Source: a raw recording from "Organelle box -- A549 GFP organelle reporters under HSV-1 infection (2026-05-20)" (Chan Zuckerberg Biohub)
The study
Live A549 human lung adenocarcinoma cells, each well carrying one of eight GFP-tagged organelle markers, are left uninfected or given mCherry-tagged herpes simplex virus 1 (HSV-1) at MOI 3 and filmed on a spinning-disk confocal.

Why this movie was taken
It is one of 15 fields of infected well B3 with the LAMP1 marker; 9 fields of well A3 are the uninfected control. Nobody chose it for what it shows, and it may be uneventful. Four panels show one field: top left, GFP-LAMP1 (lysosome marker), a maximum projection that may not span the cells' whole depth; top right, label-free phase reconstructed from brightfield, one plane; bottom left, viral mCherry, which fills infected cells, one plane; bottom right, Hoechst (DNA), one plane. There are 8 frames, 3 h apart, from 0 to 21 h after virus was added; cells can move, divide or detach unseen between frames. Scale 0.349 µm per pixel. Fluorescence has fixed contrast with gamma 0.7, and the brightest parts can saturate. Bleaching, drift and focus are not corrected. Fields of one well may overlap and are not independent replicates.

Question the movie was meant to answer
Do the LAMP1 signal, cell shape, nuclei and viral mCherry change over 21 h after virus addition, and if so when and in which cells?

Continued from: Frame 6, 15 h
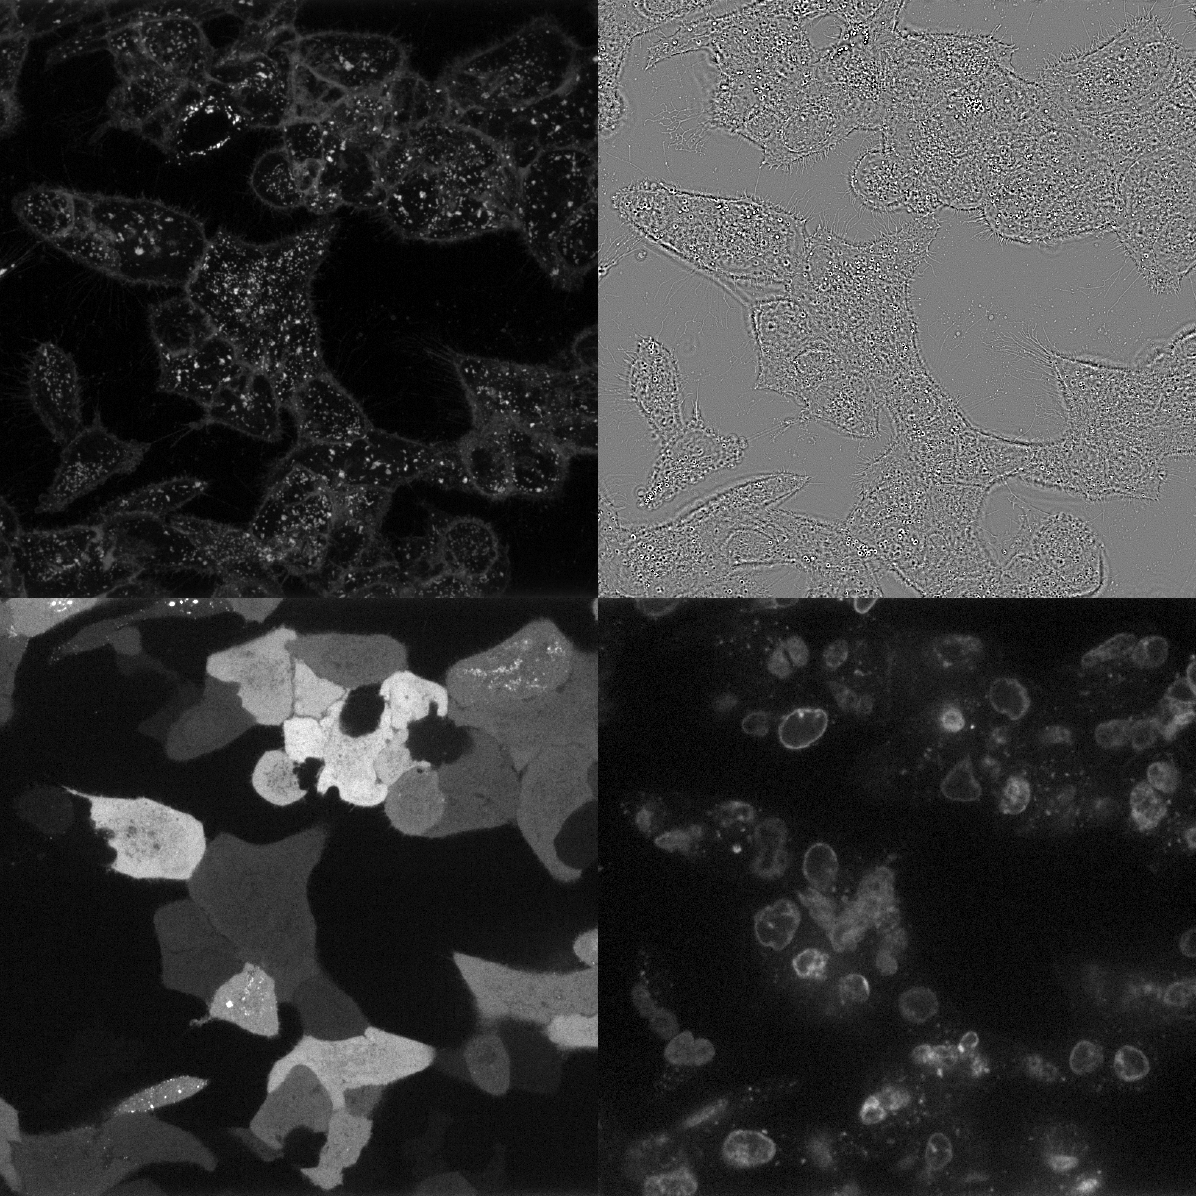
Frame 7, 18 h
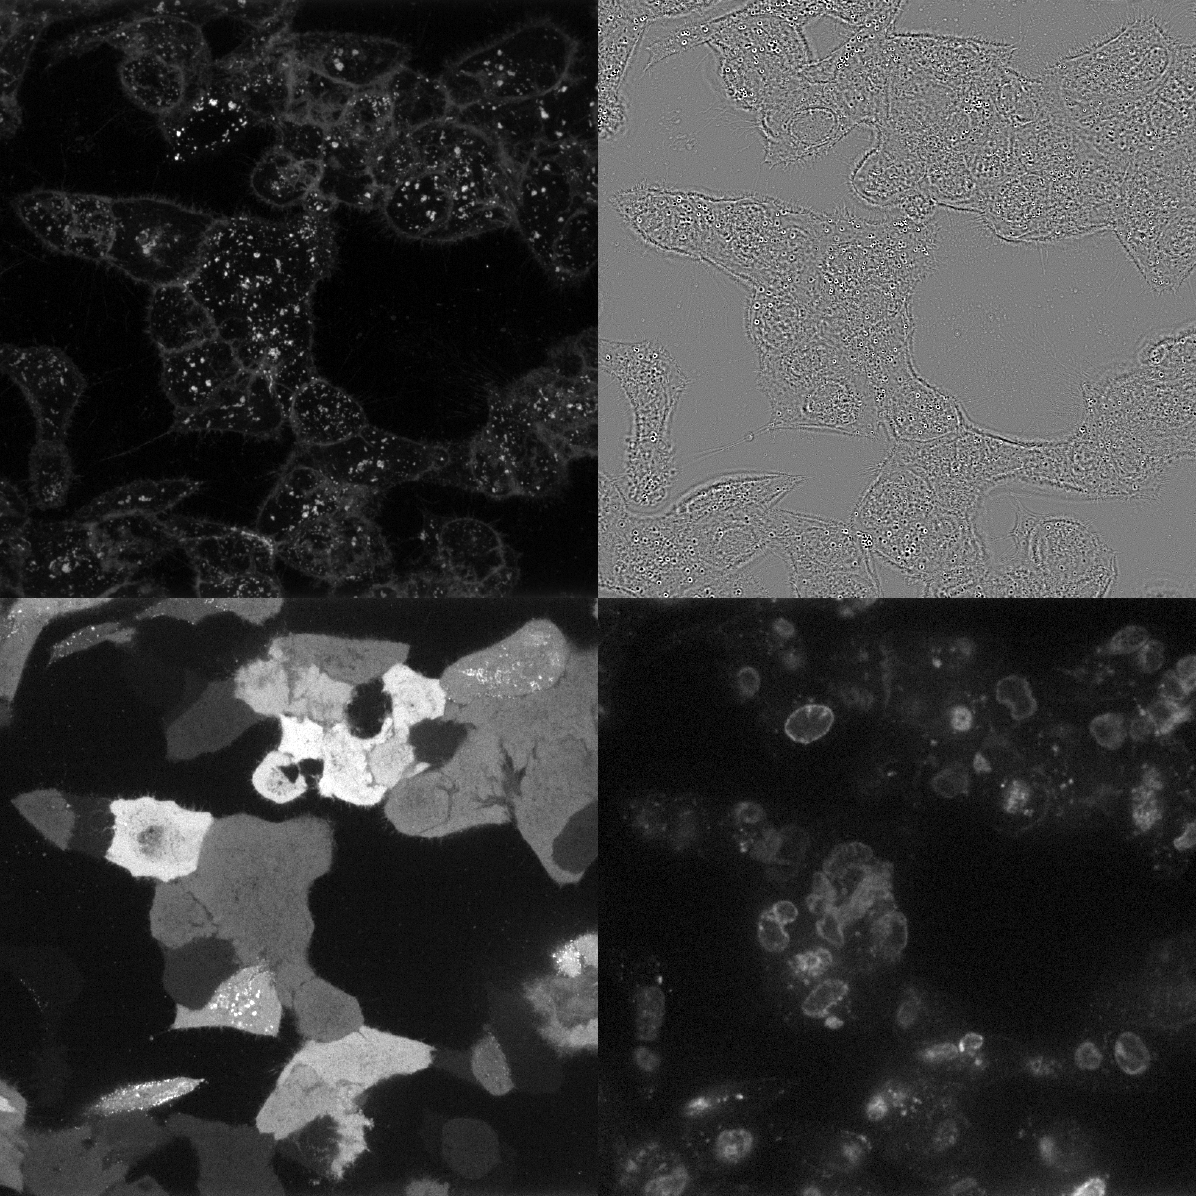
The probable syncytium at the centre is maturing, and late infection is reshaping the lysosomes. Around its V-shaped chromatin mass, rounded, rimmed nuclear lobes now form a rosette, as expected when nuclei gather in a fused cell. Its mCherry has more than doubled, and its left and lower-right neighbours have stayed at nearly its level, as they were at 15 h, while the small cell between them stays about a third as bright. Narrow cytoplasmic connections would explain such matching, although LAMP1 still outlines these neighbours and parallel expression would look similar. Upper-right cells that differed about threefold at 12 h have also evened out, across irregular dark seams that may be remnants of their borders.

In the central cell and the upper-right group, LAMP1 puncta are fewer and larger. Fusion, swelling or failed degradation of lysosomes could each do this, as could clustering seen in projection. The bright broad cell at the left has contracted, and its scattered mCherry-poor patches have given way to one central patch where LAMP1 puncta gather. This suggests endolysosomal or Golgi-derived membranes collecting near the cell centre, which excludes soluble mCherry; in other cells HSV-1 draws lysosomes toward the nucleus (PMC7948757).

The triangular cell's mCherry puncta have become more prominent, so protein is still gathering or being sequestered there, but their compartment remains unresolved. A flat cell at the right edge has retracted raggedly, consistent with advancing cytopathic damage.

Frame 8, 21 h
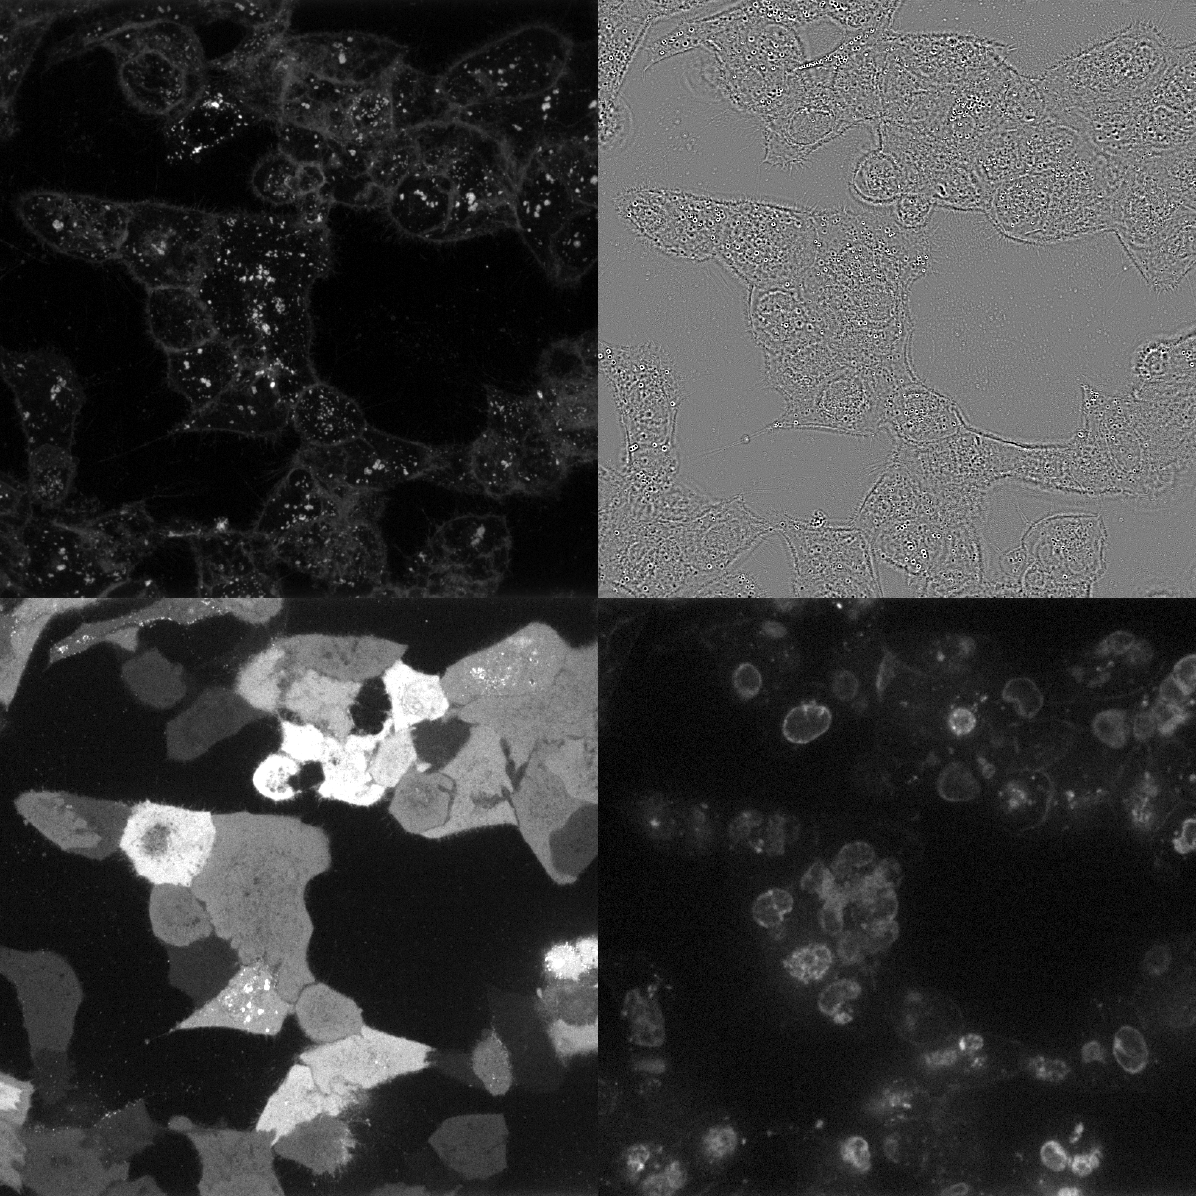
Infection at 21 h is still recruiting late cells while early ones change further. The hourglass-shaped cell at the left and a rounded cell in the upper left have become weakly mCherry-positive, from delayed expression or secondary spread. One cell enclosed by the brightest cluster shows no more mCherry than glow from its neighbours could explain, so its infection is undecided.

In the broad central cell, scattered LAMP1 puncta have gathered over the nuclei as coarser clusters, more than overall dimming would explain. Lysosomes are probably moving inward on rearranged microtubules, though fusion of lysosomes may contribute. The rosette of rounded nuclear lobes has become more compact, which fits several nuclei pulled together in one syncytium better than one distorted nucleus, although a single plane cannot count them.

The left neighbour has rounded up with a sharp border and still matches much of the central cell in mCherry. Either it stays joined out of this plane or the two express in parallel. The punctate spindle cell at lower left has disappeared, perhaps by detachment.

Nuclear remodelling followed mCherry in the best-tracked cell, and coarser lysosomes appeared later. Gaps now cover about 40% of the field. They opened before most cells were positive, whereas the uninfected sheets closed their gaps over the same hours, so the loosening most likely belongs to infection, including cells not yet visibly expressing.

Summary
HSV-1 delivers its genome to the nucleus, expresses and replicates it there, then redirects cell membranes and cytoskeleton for assembly. In this A549 sheet, mCherry was undetectable at 0 and 3 h, faint in one cell at 6 h, present in about a dozen by 9 h and in most by 15 h. Cells entered this phase out of step, and some became positive only by 21 h. Hollow nuclei with rim Hoechst appeared from 9 h and multiplied by 15 h, consistent with replication compartments displacing chromatin (PMC6832731), although no viral DNA marker confirms this. Lysosomes stayed mostly small and dispersed through early expression, then became fewer and coarser, most clearly from 15 h, and by 21 h had gathered over the nuclei of the broad central cell. That cell is probably a syncytium: between 12 and 15 h bright lysosomes from one cell spread through its whole area, with even mCherry, and nuclei formed a rosette by 18 h. Meanwhile the sheet opened from 6 h, and gaps reached about 40% of the field.

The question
All four change, cell by cell. The rise in mCherry is clear from 6 h. Nuclear change is well supported: one tracked nucleus went from even at 6 h to patchy at 9 h and hollow at 12 h as its mCherry rose, and the control nuclei viewed at 21 h stay textured. In-plane Hoechst also fell about fourfold, against up to about a third in three control fields, partly because contracting cells left the plane. LAMP1 coarsening is supported: large puncta rose from about 9% to 15–18% here, rose in two sister fields, and fell in the controls. Contraction and projection still affect individual puncta, and overall LAMP1 dimming occurs without virus. Gaps opened in all three infected fields examined but closed in the controls, so they most likely reflect infection, some of it hidden. The control well began sparser, control fields partly overlap, and each condition is one well, so replicate wells of equal density are still needed.

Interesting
1. The upper cell with very bright LAMP1 puncta has a hollow nucleus by 12 h, yet its mCherry peaks modestly at 15 h and then declines while other cells brighten greatly. Nuclear remodelling and reporter output may be uncoupled, perhaps by stalled late expression. Confidence is moderate. Staining for ICP8 and late viral proteins, matched to live tracks, would test this.

2. mCherry becomes punctate in a few cells from 15 h, notably the triangular cell, while neighbours stay diffuse. The puncta could be assembly sites, aggregates or lysosomal mCherry. The pattern is clear, its meaning is not; they do not line up with LAMP1, but the two signals come from different depths. Higher-resolution imaging with LAMP1, trans-Golgi and capsid markers, or lysosomal protease inhibition, would separate these.

3. The broad central cell probably fused with its LAMP1-bright neighbour, and upper-right cells may have fused too. Lysosome mixing, even mCherry and clustered nuclei agree, so confidence is moderate to high for the centre and low to moderate elsewhere. Wild-type HSV-1 rarely fuses cells (PMC5962101), so a syncytial variant or an effect of this cell line is worth checking. The V-shaped nucleus was already large before visible mCherry, so some multinuclearity may predate infection. Mixing cells with two cytoplasmic labels, plus z-stacks with lamin and membrane labels filmed more often, would tell.

